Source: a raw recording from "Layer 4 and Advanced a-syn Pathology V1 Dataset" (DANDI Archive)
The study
Alpha-synuclein preformed fibrils, which seed Lewy-like aggregates, were injected into mouse primary visual cortex (V1). Neuronal calcium was then imaged in vivo to follow activity in layer 4 (Scnn1a-Cre:GCaMP8s mice, 3-6 months after injection) and at advanced pathology (Thy1-jRGECO1a mice, 11-13 months).

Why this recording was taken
It is one of many in the collection, and was not chosen for what it shows. It is a visual stimulation run (labelled DG, read as drifting gratings) in a live Scnn1a-Cre:GCaMP8s mouse, 5 months after injection. The file does not say whether this mouse got fibrils or was a control, and stimulus times are not stored. Two-photon imaging shows GCaMP8s, targeted mainly to layer 4 excitatory neurons; it brightens when they fire and does not label aggregates. Left: fluorescence, fixed contrast. Right: same field, dF/F above each pixel's 30th percentile in the clip, 0% (black) to +75% (white); fine speckle is noise and embossed edges are tissue motion. The clip is a 59.6 s excerpt (raw frames 303-902 of 1500, 10 Hz), 4 raw frames averaged per frame (0.4 s), rigidly aligned and smoothed, so brief events are blurred. Scale not recorded; the picture may be rotated or mirrored.

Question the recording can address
Which parts of the field change in brightness during the run, when, and are any changes shared or separate?

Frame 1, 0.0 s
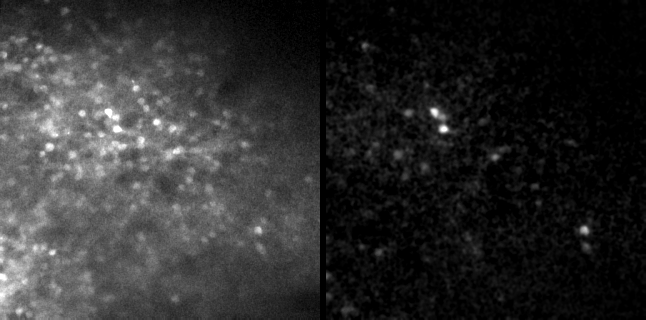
Layer 4 excitatory neurons in the visual cortex of a live mouse are firing sparsely here: a few are well above their own baseline while most are near it. These cells are the main cortical target of visual input from the thalamus, which they pass on, largely to layer 2/3. When one spikes, calcium enters through voltage-gated channels and binds GCaMP8s, which brightens within tens of milliseconds and fades more slowly, so each bright soma reports recent firing. In mouse V1, neighbouring cells often prefer different grating orientations, so each drifting grating should recruit a scattered subset. The study asks whether seeded alpha-synuclein aggregation disturbs that activity, but this animal's treatment is unknown and aggregates are unlabelled.

Many somata are visible in the fluorescence view, over a haze that is probably neuropil and out-of-focus cells. In dF/F, two close neighbours are strongly active, with a weaker cell beside the upper one. Well away from them, another cell is active with a dimmer companion, and a handful of scattered somata are modestly raised. Some bright somata show little dF/F, so their brightness probably reflects indicator level or steady calcium. The excerpt begins mid-run, so these cells may have started firing earlier, and one frame cannot separate grating responses from spontaneous activity.

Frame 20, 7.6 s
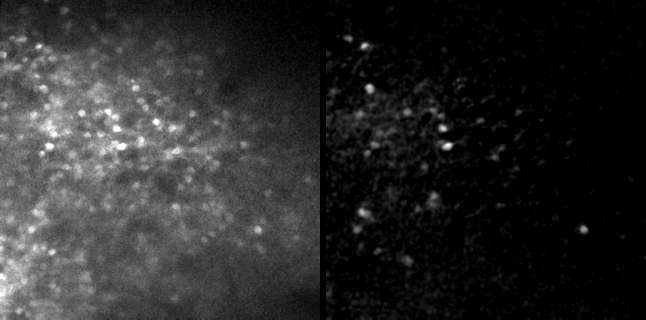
Activity is passing from one small set of layer 4 neurons to another, with separate timing even between neighbours. Of the two initially active neighbours, the upper fades by 2.4 s, returns briefly near 6.4 s and is quiet again now; the lower dims around 4-5 s, then recovers. A cell just below them comes on after 5 s and is now among the strongest. Meanwhile, another close pair lights up by 4 s, peaks at 4.8-5.2 s together with a cell above it and has largely faded by 7.6 s; that upper cell, one of the strongest responders here, declines over about 3 s. A lower-left cell joins briefly at 6.8 s. The isolated distant cell is raised at each sampled time, while its companion has dropped out. GCaMP8s signals usually decay within about a second, so this cell has probably kept firing or fired repeatedly.

Successive gratings recruiting differently tuned cells could explain this turnover, but so could spontaneous firing. The diffuse haze also rises and falls across much of the field; shared neuropil activity is possible, but embossed edges now point to tissue movement contributing.

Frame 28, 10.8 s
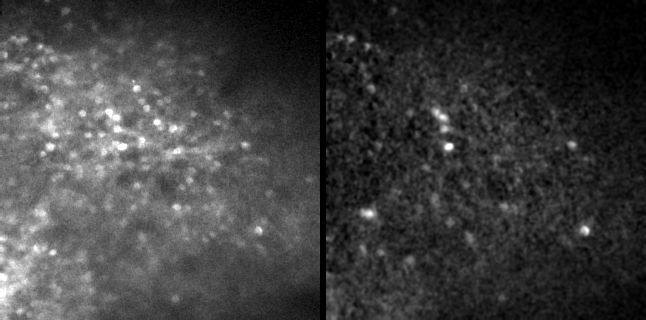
Layer 4 firing stays sparse and separately timed, but two broader rises in signal now overlie it. In the central cluster, the cell that came on after 5 s stays strongly active throughout, so it is probably spiking repeatedly. The cell beside the upper of the two initially active neighbours, only weakly raised at 7.6 s, surges by 8.4 s to become one of the strongest and declines stepwise to 10.4 s, more slowly than a single brief GCaMP8s transient usually would, suggesting that its firing tapers off. The upper neighbour itself rises less at 8.4 s and is low again by 10.0 s; both are up once more at 10.8 s. Meanwhile, a lone soma far below is raised at 9.6 s and weaker by 10.8 s, while several cells in the opposite, upper part of the field have quietened.

The diffuse signal rises at 8.4-8.8 s, falls, and rises again at 10.8 s, when the isolated distant cell, the lower-left pair and a cell at the sparse edge also brighten. A shared input to cells and neuropil could do this, but so could a small focus shift; without stimulus times, neither rise can be tied to a grating.

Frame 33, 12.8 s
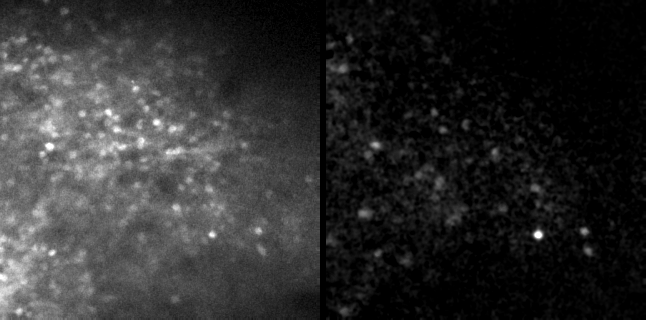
Layer 4 activity is handing over again: the central cluster winds down while other cells start at different times. The cluster cell that came on after 5 s drops steadily from 10.8 s and is near baseline by 12.4 s, as expected if its firing stops and calcium is cleared. One active neighbour falls alongside it, while the two initially active neighbours fade more slowly. A cell to their left brightens at 11.2 s, peaks around 11.6 s and then declines, while a soma near the isolated distant cell switches on by 11.6 s and stays the strongest through 12.8 s, probably by firing repeatedly. The distant cell weakens as its companion returns at 12.0 s.

The diffuse signal falls after 11.6 s by about 9% in cell-rich tissue and 7% in the sparse tissue, while the newly active soma stays high. That soma's response is therefore separate from the haze. A loss that scales with local brightness does not look like stray light, which would add the same amount everywhere; it fits shared neuropil activity, or a small change in focus or excitation light. Differently tuned grating responses could explain the handover, as could spontaneous firing.

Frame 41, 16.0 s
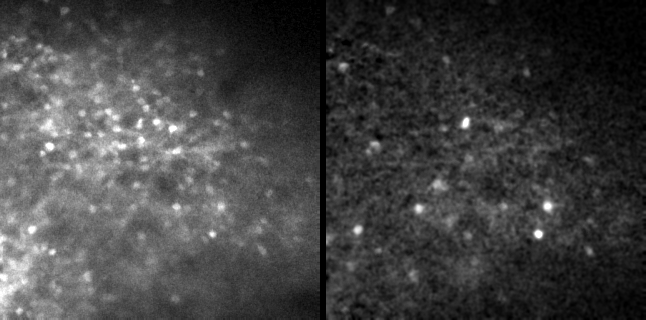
Layer 4 falls into a lull, then several separate neurons switch on almost together. Most somata and the haze sink toward baseline by 14.4 s. The exception is the soma near the isolated distant cell, which declines gradually through 15.6 s, too slowly for one brief GCaMP8s transient, so its firing probably tapers. A loose group in the central cluster rises weakly at 14.8 s, but has mostly faded by 15.6 s.

At 16.0 s, the tapering soma surges again. A cell just above it and one in the central cluster, both only faintly raised at 15.6 s, become strong, and two scattered cells toward the lower left appear from near baseline. This near-synchrony across distant cells, with most neighbours much weaker, suggests shared input reaching a selective subset, such as a grating onset or a spontaneous network event. The haze rises too, by about a fifth over its level at 15.2 s in both cell-rich and sparse tissue; it looks least in the cell-poor corner partly because dim areas are damped in dF/F. So even a spread fits widely shared neuropil activity, but a change in focus or excitation light would look similar.

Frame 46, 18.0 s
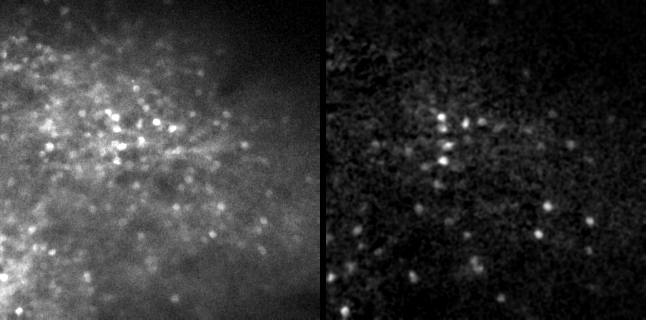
Layer 4 activity that began nearly together at 16.0 s now spreads as staggered recruitment rather than ending as one brief volley. The first responders diverge: the strong central-cluster cell holds through 16.8 s and then dims, the two scattered lower-left cells fade, and the cell above the previously tapering soma stays active while that soma dips and then recovers. Cells to the right of the central one peak around 16.8 s.

A tight column of neighbours to its left then switches on in two steps: the upper two are strong by 17.2 s, and the lower two come on at 17.6 s, the lowest peaking at 18.0 s. The haze drops sharply at 18.0 s while these somata stay high, so their responses are largely separate from it, and the stepwise onsets make a single focus shift an unlikely cause.

Layer 4 cells with different preferred orientations, or receptive fields crossed by a grating bar at different moments, could produce such stagger; spontaneous local activity remains possible.

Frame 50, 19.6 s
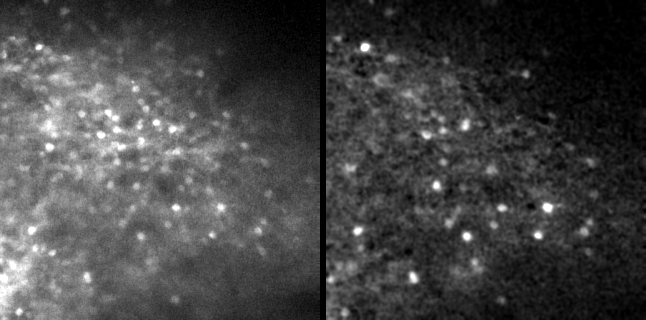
Layer 4 activity hands over again: the column recruited by 18.0 s winds down and a more scattered set takes its place. The column's third and fourth cells fade steadily to low levels by 19.2 s, as calcium is cleared, while the upper two decline but stay modestly raised. A soma just below the column and another farther down, both only faint at 18.4 s, brighten at 18.8 s and stay strong, so they probably keep firing. They start while the haze is still low, so the haze cannot explain their onset.

By 19.2 s, a cell left of the column and a distant one at the upper-left edge switch on, the latter very strongly. The cell above the earlier tapering soma stays active throughout, while that soma dips and returns at 19.6 s.

Between 18.8 and 19.6 s the haze rises about 14% in the cell-rich region and 10% in the sparse tissue, least in the darkest corner, where little signal can be measured. Such a rise, scaling with local brightness, fits shared neuropil activity better than stray light, though a focus shift remains possible. A change of grating could cause this handover, as could spontaneous network activity.

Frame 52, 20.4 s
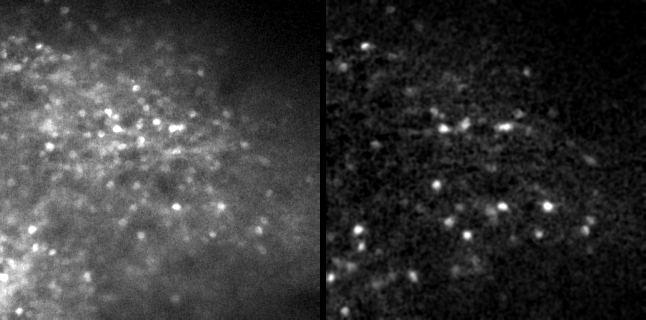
Layer 4 neurons swap activity within the central cluster while several cells elsewhere keep firing. A cluster cell that was strong at 19.6 s dims by 20.0 s and is near baseline at 20.4 s, whereas its immediate right-hand neighbour climbs from moderate to strong. Farther right, one soma or an abutting pair starts at 20.0 s and is bright by 20.4 s; its sideways stretch could be partly movement. These opposite changes among close neighbours fit cells with separate tuning or spike timing.

The upper-left cell declines from its peak and the earlier tapering soma dims again, but the cell above that soma and the two lower somata recruited around 18.8 s stay high, so they probably continue to spike. Meanwhile the haze falls in steps across the cell-rich region. The cluster's new responses grow against that fall, so shared neuropil signal cannot account for them. Either a grating response or spontaneous firing remains possible.

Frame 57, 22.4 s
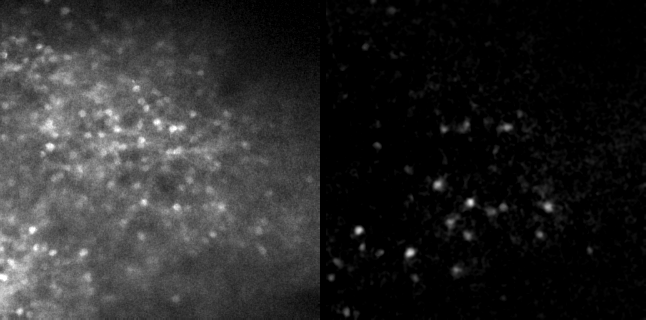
Most active layer 4 neurons wind down together while two start late, one after the other. The central-cluster cells and the strong upper-left cell fade over about 2 s, and several lower somata dim too. This is slower than a single brief GCaMP8s transient, so their firing probably tapers. Such a shared decline could reflect adaptation to, or loss of, a common visual drive, or a spontaneous episode ending. The upper cell of the lower-left pair stays strong throughout, so it probably keeps firing while its lower partner weakens.

Against this decline, a soma to the right of that pair appears faintly at 21.2 s and peaks around 22.0 s. A second, nearer the middle of the lower field, is faint at 21.6 s and strong at 22.0 s. Both remain clear at 22.4 s, when the haze drops abruptly to very low levels, so their responses are separate from it. That drop may be neuropil quietening or a focus shift, and it may exaggerate the last step of dimming in other cells.

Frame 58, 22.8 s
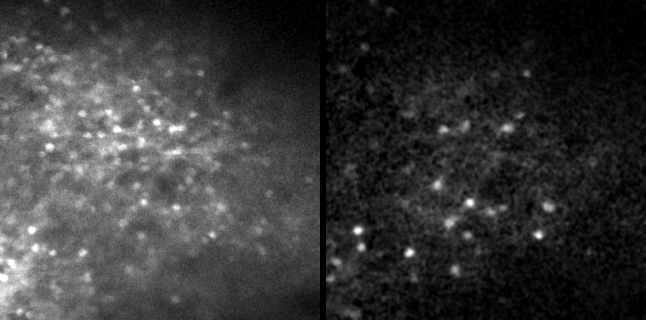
Layer 4 keeps a small set of neurons active after the decline, and individual cells shift within it rather than the group restarting together. The two late starters in the lower field stay strong, as does the upper cell of the lower-left pair. Their signals have outlasted a typical brief GCaMP8s transient, so these cells probably keep firing. The pair's lower partner, weakening before, brightens clearly by 22.8 s, suggesting renewed spiking. Of two neighbours to the right of the active group, the lower jumps nearly threefold in dF/F, while the upper rises no more than the haze around it.

The haze partly rebounds over much of the field within 0.4 s, by about 13% in cell-rich tissue. That makes the dip at 22.4 s look brief and leaves a focus shift plausible alongside neuropil activity. The haze may lift weak cells a little, but cannot explain such unequal changes in two neighbours. Whether a grating drives this remains unknown.

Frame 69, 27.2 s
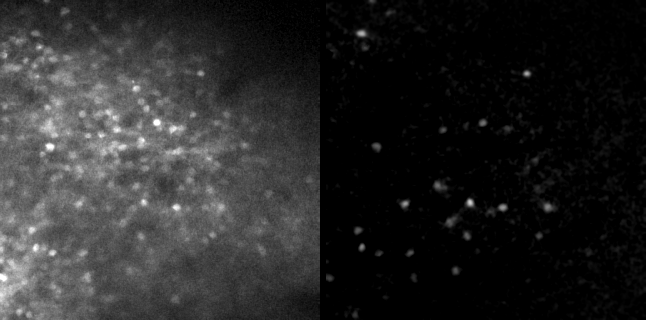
Layer 4 neurons split here between a persistently active core and cells that start and stop independently, before a field-wide drop in signal. A lower-central soma stays well above baseline throughout, far longer than one GCaMP8s transient, so it is probably spiking repeatedly. The lower-left pair and the late starter to its right peak around 23.6 s, then fade over several seconds, as expected if firing tapers.

A cell at the left edge of the central region is faint at 23.6 s, strong at 24.4 s and fades thereafter, while one at the sparse upper edge builds and holds past 26 s. The two right-hand neighbours trade places: the lower is stronger at 23.6 s, the upper by 24.4 s, with the lower returning by 25.2 s. Separate tuning or spontaneous spiking could explain this.

At 27.2 s the haze falls by about 8%, back to its baseline, through neuropil quietening or a focus shift, which may exaggerate the dimming. Yet an upper-left cell and one between the lower-left pair and the core brighten against it, so their onsets are probably real firing.

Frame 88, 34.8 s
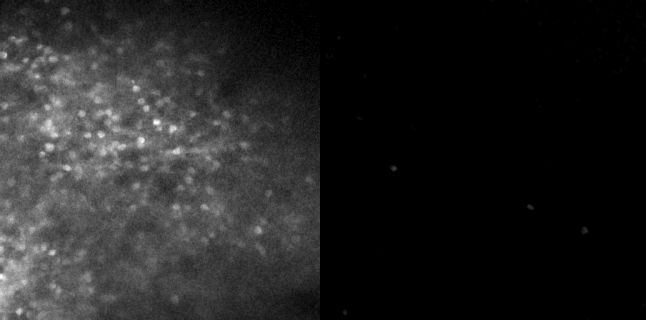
Layer 4's persistent core winds down, and a much smaller, changing set of neurons takes over before signal nearly vanishes across the field. The haze returns by 28.4 s, yet the core cells are weaker and mostly lost by 29.6 s. The image softens slightly around 30 s, but is sharp again by 32 s with the core still near baseline, so the decline probably reflects reduced firing and calcium clearance rather than focus. The upper-left cell stays strong through 29.6 s, which supports real, probably repeated, firing.

At 29.6 s a cell at the lower right and one at the lower-left edge are nearly as strong, and both are weaker by 31.2 s. A left-edge cell and another lower-right soma stand out by 32.4 s. By 33.6 s the left-edge cell has faded, the lower-right soma persists, and a soma left of centre is newly active.

At 34.8 s only a few of these last cells remain, dimly. Between 34.0 and 34.8 s the haze drops about 15% in cell-rich tissue and 13% in sparse tissue; so uniform a loss favours a focus or light-level change over simultaneous silencing, although widely shared neuropil may also have quietened. Differently tuned grating responses or spontaneous firing could explain the earlier turnover.

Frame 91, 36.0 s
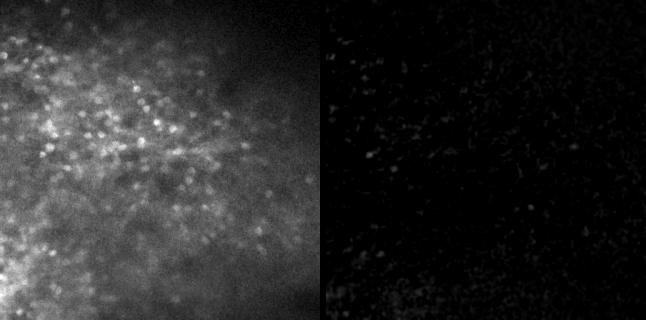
Layer 4 stays nearly quiet, with one neuron responding while the last active cells fade. A soma just up and to the left of the left-of-centre survivor is at baseline at 34.8 s, appears at 35.2 s and is the strongest cell at 35.6 s, at only about 15-20% above baseline, and holds that level at 36.0 s. It rises while the field is otherwise dark, so shared haze cannot explain it; a few spikes probably do. The lower-right soma fades by 35.6 s, and the other two survivors weaken, as expected if firing stops and calcium is cleared.

At 36.0 s, faint signal returns across the field, including the cell-poor corner, so the slight reappearance of several somata, among them the lower-left pair, is not good evidence of renewed spiking. The same somata stay recognisable throughout, which argues against a large focus shift; a small one, a light-level change or partial neuropil recovery remains possible. The lull could be a gap between gratings, but stimulus times are unknown.

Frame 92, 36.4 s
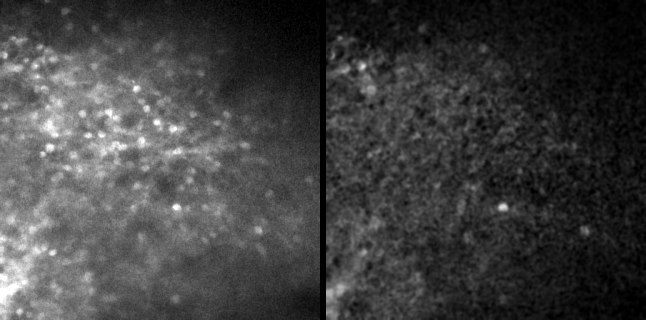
Layer 4 leaves its lull within 0.4 s: one lower-central neuron responds strongly while diffuse signal returns around it. This soma was near baseline at 36.0 s and now far exceeds the haze and its neighbours, in raw fluorescence as well as dF/F, so it has probably just fired a burst of spikes. A cell toward the lower right rises more modestly, and two upper-left somata brighten clearly too, though embossed edges beside them make movement a possible cause there.

The haze rises about 20% in cell-rich tissue, 11% in the sparse tissue and 7% in the cell-poor corner, where the dF/F view understates it. This gradient fits shared neuropil activity better than a uniform change in light. Few somata stand out from it, so broad input may have arrived while few cells spiked. Somata look less distinct because of the added haze; fine detail has not blurred, so nothing here points to a focus shift, though a small one cannot be excluded. The two left-of-centre survivors no longer stand out, consistent with calcium clearance. A grating onset or a spontaneous event could have ended the lull.

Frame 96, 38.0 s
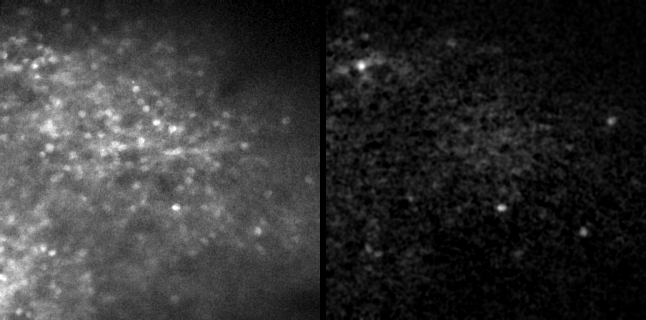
Layer 4's broad rise proves short, while a few neurons keep responding and another joins as it ends. The haze peaks at 36.8 s and sinks in steps. A central-cluster cell and a lower-left soma rise with it and are largely lost by 37.6 s, so they may have fired briefly to shared input, although the haze adds to their signal.

The lower-central soma stays bright throughout, and the lower-right cell peaks at 36.8-37.2 s before falling by nearly half. The lower-central signal outlasts a usual brief GCaMP8s transient, so repeated spiking is likely there, and the lower-right cell's slow fall suggests firing that tapers. The upper of the two upper-left somata strengthens to become the brightest by 38.0 s, after the embossed edges of 37.6 s have mostly subsided; this favours real firing over the movement suspected earlier. Its lower partner fades.

A soma in the sparse right-hand tissue is barely visible at 37.6 s and clear by 38.0 s, in fluorescence too, against falling haze, so it has probably just spiked. These separate time courses fit differing tuning or spontaneous firing.

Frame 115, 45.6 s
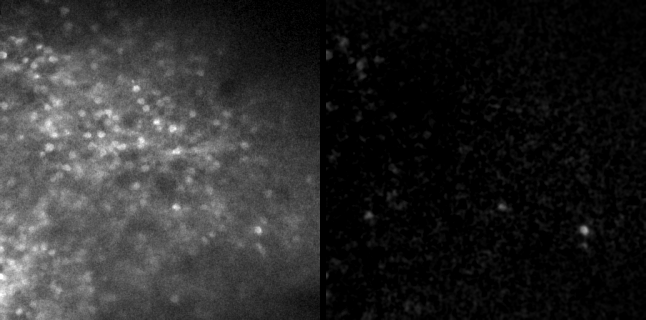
Layer 4 replaces its active set again, mostly one neuron at a time, then falls back toward quiet. The sparse right-hand soma is back near baseline by 39.2 s, as a brief burst would leave it. The strong upper-left cell and the lower-central soma are still bright then, but dim by 40.4 s, as their firing probably stops and calcium is cleared. A neuron left of the lower-central soma appears by 40.4 s, peaks around 41.6-42.0 s and has mostly faded by 43.2 s; a bottom-edge cell is raised only around 41.6-42.0 s.

By 43.2 s a soma farther left is strongest, then fades through 45.6 s. The lower-right cell, lost at 39.2 s, returns by 43.2 s and strengthens by 44.4 s, so it has probably resumed spiking. Between about 42 and 44 s, thin curved lines brighten across the lower field, one leading toward the lower-central soma; they are probably active neurites, though slight movement of fine structures could also show them.

The haze's small rise at 41.6-42.0 s is not matched in the lower-central soma, which climbs moderately only from 42.4 s, separating the two signals; a second small rise at 44.0 s is gone by 44.4 s. Weak, crescent-like upper-left signals may be movement. Gratings or spontaneous firing could explain this turnover.

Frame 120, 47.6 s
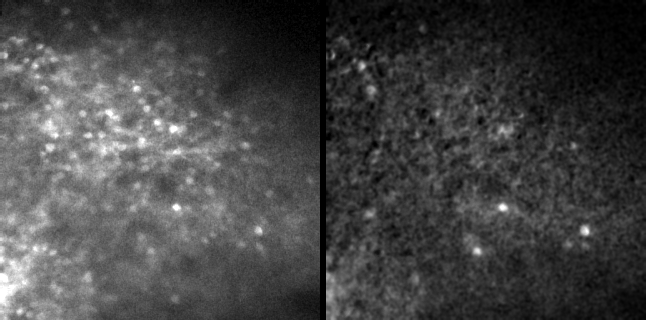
Layer 4 dips into another brief lull and leaves it within about a second, while two neurons stay active across it. The lower-central soma, faint at 45.6 s, strengthens by 46.0 s, and both it and the lower-right cell remain above baseline at 46.4-46.8 s, when the haze nearly vanishes. Haze therefore cannot account for their signals, and continued spiking probably does. The somata stay distinct in fluorescence during the dip, which argues against a large focus shift and leaves quieter neuropil or a small change in focus or light level.

As haze returns at 47.2 s, a soma below and left of the lower-central cell appears from baseline with a dimmer patch beside it; by 47.6 s it is strong, and both persistent cells have brightened, probably through new spiking. From 46.8 to 47.6 s the haze rises by nearly 30% in both cell-rich and sparse right-hand tissue; the cell-poor corner looks quieter largely because dim areas are damped in dF/F. Widely shared neuropil input that drives only a few cells to fire strongly would fit, but so even a rise does not exclude a light-level or focus change. Embossed edges make the upper-left rises less certain. A grating onset or a spontaneous event could explain the rebound.

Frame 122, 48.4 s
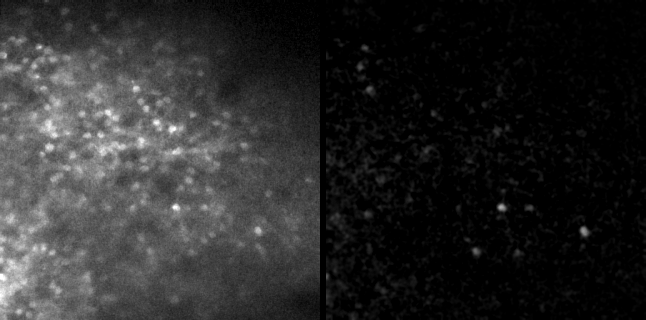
Layer 4's rebound is brief: the diffuse signal sinks in two steps and is nearly gone by 48.4 s, leaving the same three lower-field neurons as the main active cells. The lower-central and lower-right somata stay strong through 48.0 s and then dim further, so they probably kept spiking beyond the haze's peak. The recently recruited soma below and to the left weakens from 48.0 s, and the dim patch beside it is lost by 48.4 s, as expected if a short burst ends and calcium is cleared. The small companions near the lower-right cell and the central-cluster signal also fade, though falling haze contributes.

Against this fall, a soma to the right of the lower-central cell and another below it become faintly visible at 48.4 s, so they may have just fired. Somata look crisper in fluorescence because the haze has gone; fine detail itself has not sharpened, so a focus shift is not needed to reveal them. The haze falls about 15% in both cell-rich and sparse tissue, as neuropil quietening after a grating or a spontaneous event could do, or a change in light level.

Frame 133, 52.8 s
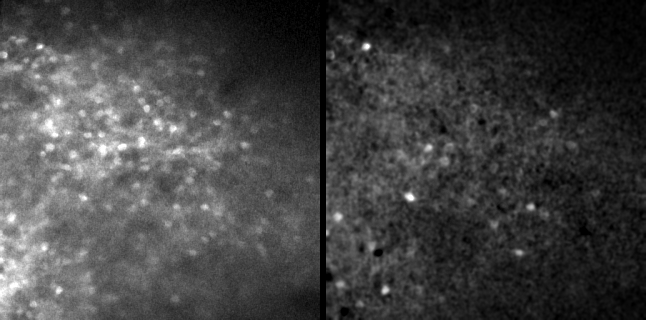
Layer 4 passes through another lull with a few neurons still above baseline, then rebounds within 0.8 s. By 49.2 s the lower-central soma fades and the lower-right one is nearly lost, while the soma to the lower-central cell's right becomes strong, joined by left-edge and lower-left cells. That soma peaks at 49.6 s and stays bright after the haze falls away, which favours real firing.

From 50.0 to 52.0 s the field is almost dark. The right-hand soma dims only slowly and the other two weaken, so sparse spiking probably continues before tapering.

By 52.8 s a soma below and left of the central cluster and an upper-left cell, both at or near baseline at 52.0 s, are strong in fluorescence too, probably after bursts of spikes. The left-edge, lower-left and a central-cluster cell also rise. The haze returns more strongly in cell-rich tissue, by about 25% against 17% in the sparse tissue, fitting shared input with selective recruitment, although dark spots at some lower-left somata, now below their own baseline, suggest local movement, a small focus drift or quieter cells. A grating onset or a spontaneous event could explain it.

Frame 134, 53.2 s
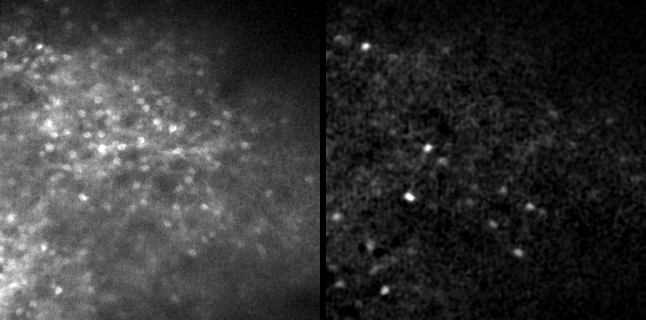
Layer 4's shared rise drops by about half within 0.4 s, while the neurons recruited with it keep responding. The haze falls across the cell-rich tissue, yet the soma below and left of the central cluster and the upper-left cell stay strong. The central-cluster cell even brightens against the fall, so it has probably added spikes. This separates these responses from the haze and supports real firing over the movement suspected at 52.8 s, although dark spots persist beside a lower-left soma.

The lower-left cell and two moderately raised somata in the lower field also hold, while the lower-central soma, so active before, is at baseline. The left-edge cell and a soma at the upper right of the cell-rich region dim; losing haze probably exaggerates their decline. The central cell's lower-right neighbour stays only modestly raised, so firing differs even between close cells.

A brief volley of shared neuropil input that leaves a few cells spiking would fit, whether grating-driven or spontaneous. A small focus or light-level change could also remove haze this fast.

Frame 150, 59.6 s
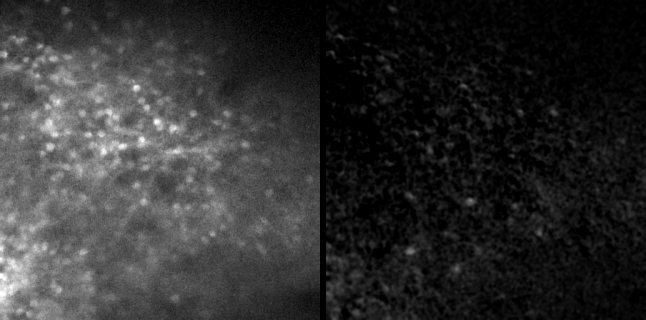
Layer 4 goes through one more lull and several short shared rises, then ends the excerpt close to quiet. By 54.4 s the haze is nearly gone, yet the central-cluster cell, the soma below and left of it, and the upper-left and lower-left cells stay above baseline, probably through continued spiking. As haze returns at 54.8 s, a neuron abutting the central cell on its lower side surges from near baseline, so the two now appear as one elongated bright body. The lower-left cell doubles and an upper-left patch joins by 55.2 s. The soma below and left rises only with the haze and otherwise fades, so it does not clearly share this drive.

The haze peaks again at 56.0-56.4 s, when a cell toward the sparse right side also rises; dark spots still indicate some movement or focus drift. The central pair outlasts the haze at 57.6 s and is nearly lost by 59.6 s, as expected when firing stops and calcium is cleared. Three lower-field somata rise together with a small haze rise at 58.0 s, sink, and are weakly raised again at 59.6 s, suggesting sparse, shared late firing, although the haze and movement add to it.

Shared rises therefore overlie separately timed cells to the end; gratings or spontaneous activity could drive both, and focus shifts may shape the haze.

